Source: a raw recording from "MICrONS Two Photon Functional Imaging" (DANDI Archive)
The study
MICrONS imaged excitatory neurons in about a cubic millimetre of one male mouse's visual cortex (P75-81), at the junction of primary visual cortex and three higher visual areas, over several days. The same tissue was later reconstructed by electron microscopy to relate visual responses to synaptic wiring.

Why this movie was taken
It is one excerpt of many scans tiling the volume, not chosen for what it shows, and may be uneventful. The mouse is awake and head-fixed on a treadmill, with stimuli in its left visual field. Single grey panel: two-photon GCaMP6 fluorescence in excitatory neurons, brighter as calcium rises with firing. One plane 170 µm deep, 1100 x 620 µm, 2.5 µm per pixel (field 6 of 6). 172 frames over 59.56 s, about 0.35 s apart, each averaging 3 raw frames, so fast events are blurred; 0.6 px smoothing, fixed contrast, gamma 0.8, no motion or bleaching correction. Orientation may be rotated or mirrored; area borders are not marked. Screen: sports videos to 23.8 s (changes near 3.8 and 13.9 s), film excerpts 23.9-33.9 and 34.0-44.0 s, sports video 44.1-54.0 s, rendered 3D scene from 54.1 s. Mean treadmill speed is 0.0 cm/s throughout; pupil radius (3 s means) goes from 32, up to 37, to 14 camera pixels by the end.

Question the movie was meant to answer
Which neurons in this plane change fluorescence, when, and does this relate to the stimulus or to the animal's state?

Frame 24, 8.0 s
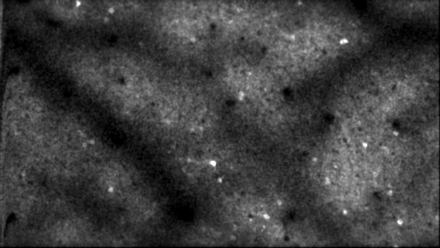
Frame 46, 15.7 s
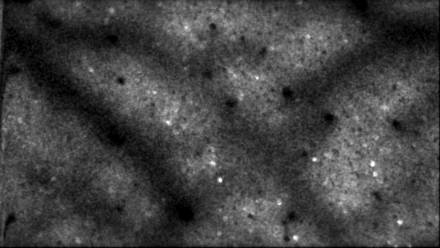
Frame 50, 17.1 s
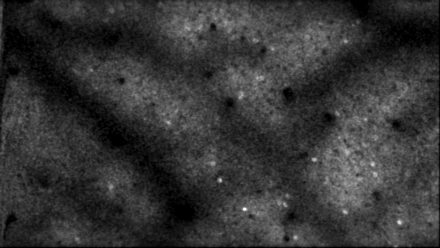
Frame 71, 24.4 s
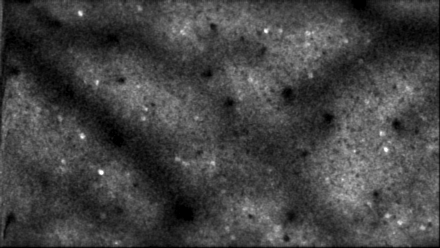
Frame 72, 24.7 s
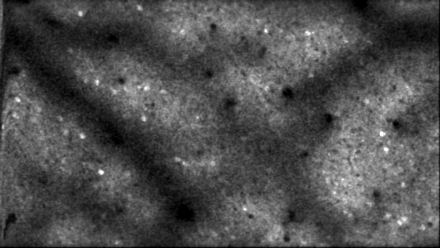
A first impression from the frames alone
The same widely spaced neurons are active in two separate epochs, in different clips. At about 8-14 s (sports) several somata are bright: the inner-edge, upper-centre and deep cells of the densest patch, the cell below the central cluster and the upper-patch cell at the vessel shadow. All five appear again in the same places at about 31-36 s (film). In between, at 20-28 s, most are weak or lost and other cells dominate. Onsets within each epoch are staggered and durations differ. The notes follow these cells one by one and do not connect the epochs. Inference: a loose assembly may be re-engaged by shared features or recurrent wiring, independent of clip identity, as reported for visual cortical ensembles in other work. The cells were chosen after viewing, so chance overlap is a real alternative.

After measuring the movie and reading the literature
Five neurons bright together twice; chance not excluded
Five scattered visual-cortex neurons of one mouse were bright together in two separate spells of a few seconds during different film clips, but many pairs of moments in the same minute share as many cells, so the match gives no good reason to call the five a group, although one minute is too short to rule that out.

The question is whether five widely spaced neurons, bright during a sports clip and again during film clips, are an assembly re-engaged regardless of the screen. The sighting is right for 5 of 5 cells in this one movie. The assembly is not supported, and this minute of data cannot exclude it.

The decisive tests could not be run: following the five through the full scan and its spontaneous period, and looking up their synapses. My correction for having chosen the windows is also powerless for so few cells; planting the real five in shuffled data was detected in 0-2% of runs.

What is seen: five stable somata with mean signals of 6 to 20 noise SD at 8-14 s, near baseline on average at 20-28 s, and 8 to 16 SD at 31-36 s. All five are together above 5 SD only within 8.4-11.1 and 32.4-35.9 s. One member is weak: the vessel-shadow spot is two touching cells, and the one that returns later was only fading in the first epoch. Drift is at most 0.2 px. Neither drift nor frame averaging would create events at five distant somata, and three times more averaging keeps all five. The short excerpt and hand-picked windows could create the pairing.

Is the overlap unusual? Of 859 candidates, 75 and 57 are bright in the two epochs and 8 in both, against 5.0 expected (p = 0.11). All eight are quiet between, against about three under independent shifts, which is a nominal excess (p = 0.002-0.018), with similar local results for other statistics (p = 0.015-0.045). But the windows were picked because they matched. Within the same movie 9-12% of whole-raster rotations (3-3.5% at a stricter limit) and 5-18% of 406 window pairs do as well. So overlap of this size is uncommon to ordinary here, not exceptional.

Do the five cohere otherwise? Outside the epochs their mean correlation is 0.03, like random active quintuples, though single pairs range from -0.31 to 0.64. Onset order differs between epochs, and activity crosses clip borders. Pupil and plane brightness give no shared state. In one movie with the same vessels no more than three of five were together, but identities are not secured.

I favour selection from many sparse responses (65%), then shared visual features (22%). Cause is inferred, not shown. Sparse, repeated movie episodes (PMC8397750) and properly tested recurring ensembles (PMC8376248) are known; the source passages read do not analyse this.

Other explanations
1. Visual features shared by the two clips (about 22%): for, natural movies, cell-specific events, a local excess over independent shifts; against, spells cross clip borders and the five dissociate in later clips. Needs the clips and eye position; not run.
2. Small recurrently wired assembly (about 8%): for, 5 of 5 together in only these two spells, local p = 0.002-0.045; against, no excess correlation outside them, different onset order, one member only a fading tail in the first epoch; in rec_15988240 never more than 3 of 5 together, identities unsecured. No synapse looked up; detection power poor.
3. Arousal or plane-wide brightening (about 3%): pupil about 37 to 25 px in epoch 1 and about 19 in epoch 2, ordinary plane brightness, overlap survives plane-signal removal. It does make a false recurrence elsewhere: 25 versus 40 s, 20 cells, p = 0.015, gone after removal.
4. Imaging or processing artefact (about 2%): see drift and saturation. Averaging 3 raw frames and 0.6 px smoothing blur onset order and mix the touching vessel pair, but cannot create separate multi-second events at five distant somata; averaging three times more keeps 5 of 5. The 60 s excerpt and hand choice of windows could create the apparent pairing, which is explanation 1 above. Raw frames not available.

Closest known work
Nearest: PMC8376248 (opened by passages): layer 2/3 pyramidal ensembles in awake mouse visual cortex, detected with circular-shift surrogates, recurring within and across days. Same: cell type, layer, style of null. Differs: statistically detected over minutes with gratings or a static screen; here five hand-picked cells in two spells. What is left as new is only the untested possibility of re-engagement by unrelated film clips in a mouse with a wiring map.
PMC8397750 (opened by passages): V1 layer 2/3 responses to a natural movie are sparse episodes, several per neuron, shared among neurons; the ordinary reading. Differs: repeated clip; spiking episodes of median 0.66 s, while fluorescence spells here last seconds.
PMC11981947 (opened by passages): same MICrONS data; similarly responding neurons preferentially connect. Differs: signal correlations over many clips.
PMC11981939 (opened by passages): source.
PMC11015011, PMC10774145 (abstracts only): background.

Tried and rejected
- Population-vector similarity with independent shifts: p < 0.001 for standardised traces, but centring makes the null strongly negative and the effect disappears for log traces (p = 0.29); listed as evidence against, given little weight. That pass had also missed the upper-centre cell (4.2 px from nearest peak); replaced in a check.
- '3 other cells against 2.7 expected' once the five are removed: biased low because the picks are taken out; not used.
- Selection-corrected maximum over window pairs: non-significant with plane removal but powerless for five cells, so not used as evidence of chance.
- Same cells in rec_15988240: vessels match (best-quadrant r 0.97 coarse, 0.78 fine) but cell patches only 0.31-0.58 with inconsistent offsets, upper-centre re-placed by hand. Pair-correlation transfer r 0.02 has no positive control. Both only weak.
- Same-window counts in other movies: no matched stimulus, mixed directions; background only.

